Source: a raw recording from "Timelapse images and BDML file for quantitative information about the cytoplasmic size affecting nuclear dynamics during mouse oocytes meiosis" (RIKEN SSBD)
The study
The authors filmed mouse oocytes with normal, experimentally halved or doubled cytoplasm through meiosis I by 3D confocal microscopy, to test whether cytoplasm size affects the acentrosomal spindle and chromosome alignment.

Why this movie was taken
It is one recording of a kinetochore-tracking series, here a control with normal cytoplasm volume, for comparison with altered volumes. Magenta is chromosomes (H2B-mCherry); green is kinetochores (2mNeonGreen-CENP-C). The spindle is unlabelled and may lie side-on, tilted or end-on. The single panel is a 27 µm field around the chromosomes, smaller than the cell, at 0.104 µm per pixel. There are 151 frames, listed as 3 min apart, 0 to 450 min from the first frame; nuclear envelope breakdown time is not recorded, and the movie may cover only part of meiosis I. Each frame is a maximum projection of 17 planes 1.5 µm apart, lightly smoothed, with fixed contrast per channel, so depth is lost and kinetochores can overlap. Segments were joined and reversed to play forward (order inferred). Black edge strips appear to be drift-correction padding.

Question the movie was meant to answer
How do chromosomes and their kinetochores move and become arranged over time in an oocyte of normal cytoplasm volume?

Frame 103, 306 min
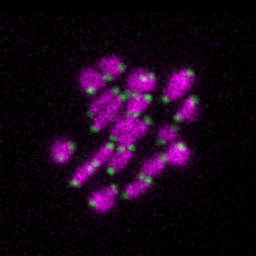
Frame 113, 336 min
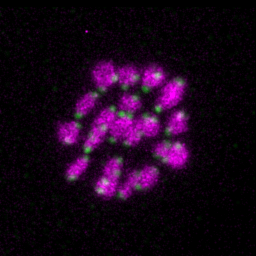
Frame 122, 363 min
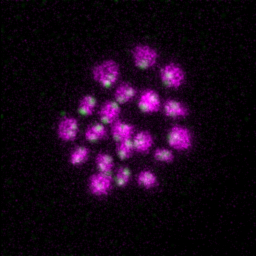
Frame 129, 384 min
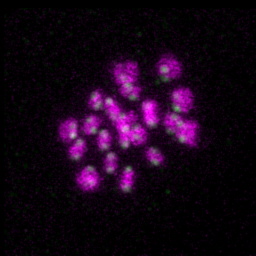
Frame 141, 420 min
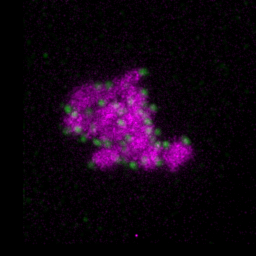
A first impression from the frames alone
The spindle axis appears to tip past end-on, sweeping through a half-turn while bivalents largely keep their neighbours. Most bivalents foreshorten together by about 345-363 min. Their CENP-C pairs then sweep in one direction through roughly 180 degrees by 393 min and reappear as rods on nearly the original projected axis. The body pattern rotates much less than the pairs. A rigid axis passing close to the line of sight would do this; simple rocking back would retrace the sweep. Inference: the spindle or whole cell flips by a large angle in under an hour without wholesale loss of biorientation. The driver is unseen and could be weak anchoring, actin or streaming forces, or a rolling cell.

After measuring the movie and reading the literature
Egg chromosomes tilt past pointing at the microscope
In one maturing mouse egg, paired chromosome markers on 12 of 20 chromosome pairs appeared to turn by about half a circle, which is best explained by a common tilt of roughly 40 to 65 degrees that the flat picture exaggerates.

The decisive test, tracking in three dimensions, cannot be run: only flat maximum projections are available. There is also no landmark to tell a turning spindle from a rolling oocyte. What follows concerns one event in one oocyte.

A meiosis I oocyte holds twenty bivalents whose kinetochores face opposite spindle poles. All twenty can be separated at 366 min. Their kinetochore pairs shorten from 2.1 to 1.0 µm as the axis approaches the viewing direction, then lengthen to 1.95 µm. The median pair direction turns from 50 degrees at 369 min through 4, -20 and -85 to -128 at 396 min. From 336 to 396 min, twelve of twenty bivalents turn by 172-223 degrees, two by 104-133, and six do not follow. The array itself twists by only 7-10 degrees, and 62% of near neighbours persist. Chromatin orientation, measured separately, shows the same sweep.

A tilt of the whole array past the viewer is the best reading. From 369 to 396 min, a rigid fit to chromosome centres alone follows nearly the same directions as the kinetochores. The centres' depth component explains 78% of the pair-vector variation, against 20% for a planar model.

Several results limit this. Before 369 min, centre-only fits disagree with the pairs: one places the axis on the opposite side early, another is degenerate, and the full-window fit is over 100 degrees off at 360-369 min. A retracing control scores 56%, above all time-shifted controls (at most 45%). Pair alignment is weak at the start (0.46), so continued biorientation is inferred. Residuals reach 0.42 µm. The biggest step, at 378-381 min, could include a longer gap between frames.

The size was overstated. Centre fits give 51-64 degrees; foreshortening suggests less, around 40-50. Projection itself produced the apparent half-turn: close to the viewing axis a modest tilt swings the azimuth widely. Overlap in projection may also mispair kinetochores, perhaps explaining some non-followers.

The half-turn was shown in none of five other movies, but only one was tracked. There, in a half-volume oocyte, the direction swung about 65 degrees and came back. Other view changes were judged by eye from sampled frames.

Driver, anchoring and attachment state are untested. The likely source paper could not be read. The nearest opened paper, from the same laboratory, recalculates the spindle axis at each time point (PMC12457643); another models the meiosis I spindle as able to rotate (PMC6959240). What remains new is one measured example, mainly useful as a caution about projections.

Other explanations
1) Rocking back on the same side with pairs mis-signed at close approach: 0.12. Against: at f127->128 the kept sign needs 11 px change, the other about 21; azimuth is followed through -12 and -80 deg without jumping back. For: R2 0.56 for the flipped case; full-window centroid fits disagree with pair signs at f121-124. 2) Independent turning of each bivalent: 0.05 for the majority, open for the 6-7 that do not follow. 3) In-plane spin: excluded, 7-10 deg twist. 4) Tracking, splice or time-gap artefact: 0.05; drift correction only translates; structure tensor agrees, but f127->128 could be a longer gap. 5) Whole-oocyte rolling rather than spindle turning (sub-question inside the best explanation): not distinguishable, about even odds. 6) True 3D flip near 180 deg: 0.02; fitted net 56-68 deg.

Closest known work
Nearest opened: PMC12457643 (opened, passages; same laboratory): takes the spindle axis from PCA of 3D chromosome positions at each time point, which makes allowance for a turning axis; passages read do not report tilting past the viewer. PMC6959240 (opened, passages): MI spindle modelled as a rigid body that translates and rotates under actin forces; 2D model, no kinetochore measurement seen. PMC8448345 (opened, passages): measured spindle rotation in mouse oocytes, but in activated meiosis II, from parallel to perpendicular to the cortex. PMC7125192 (opened, passages): separates spindle from oocyte displacement by centroids, only for spindles parallel to the plane. PMC7253481 (opened): no relevant passage. PMC3587830 (not open). Left as new: one measured example in meiosis I of a common tilt past the viewing axis with little plate twist; no new mechanism.

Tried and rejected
Import failure. Structure tensor alone fails end-on. Rigid fits on f113-124 and f116-126: the first contradicts the pair side, the second is degenerate; both count against a full 3D reconstruction. Cross-movie common-displacement search too noisy to count half-turns. In Half_L9 the third centroid component adds little (R2 0.88 planar to 0.95; components 4-6 0.89-0.90), so that movie gives a return in azimuth but only a weak geometric test. Half_L2 not tracked, bivalents merge. Held-out offset reversal and cell-landmark tests not run. Searches 11, 12, 27-29, 31, 35 found no report of such a turn.

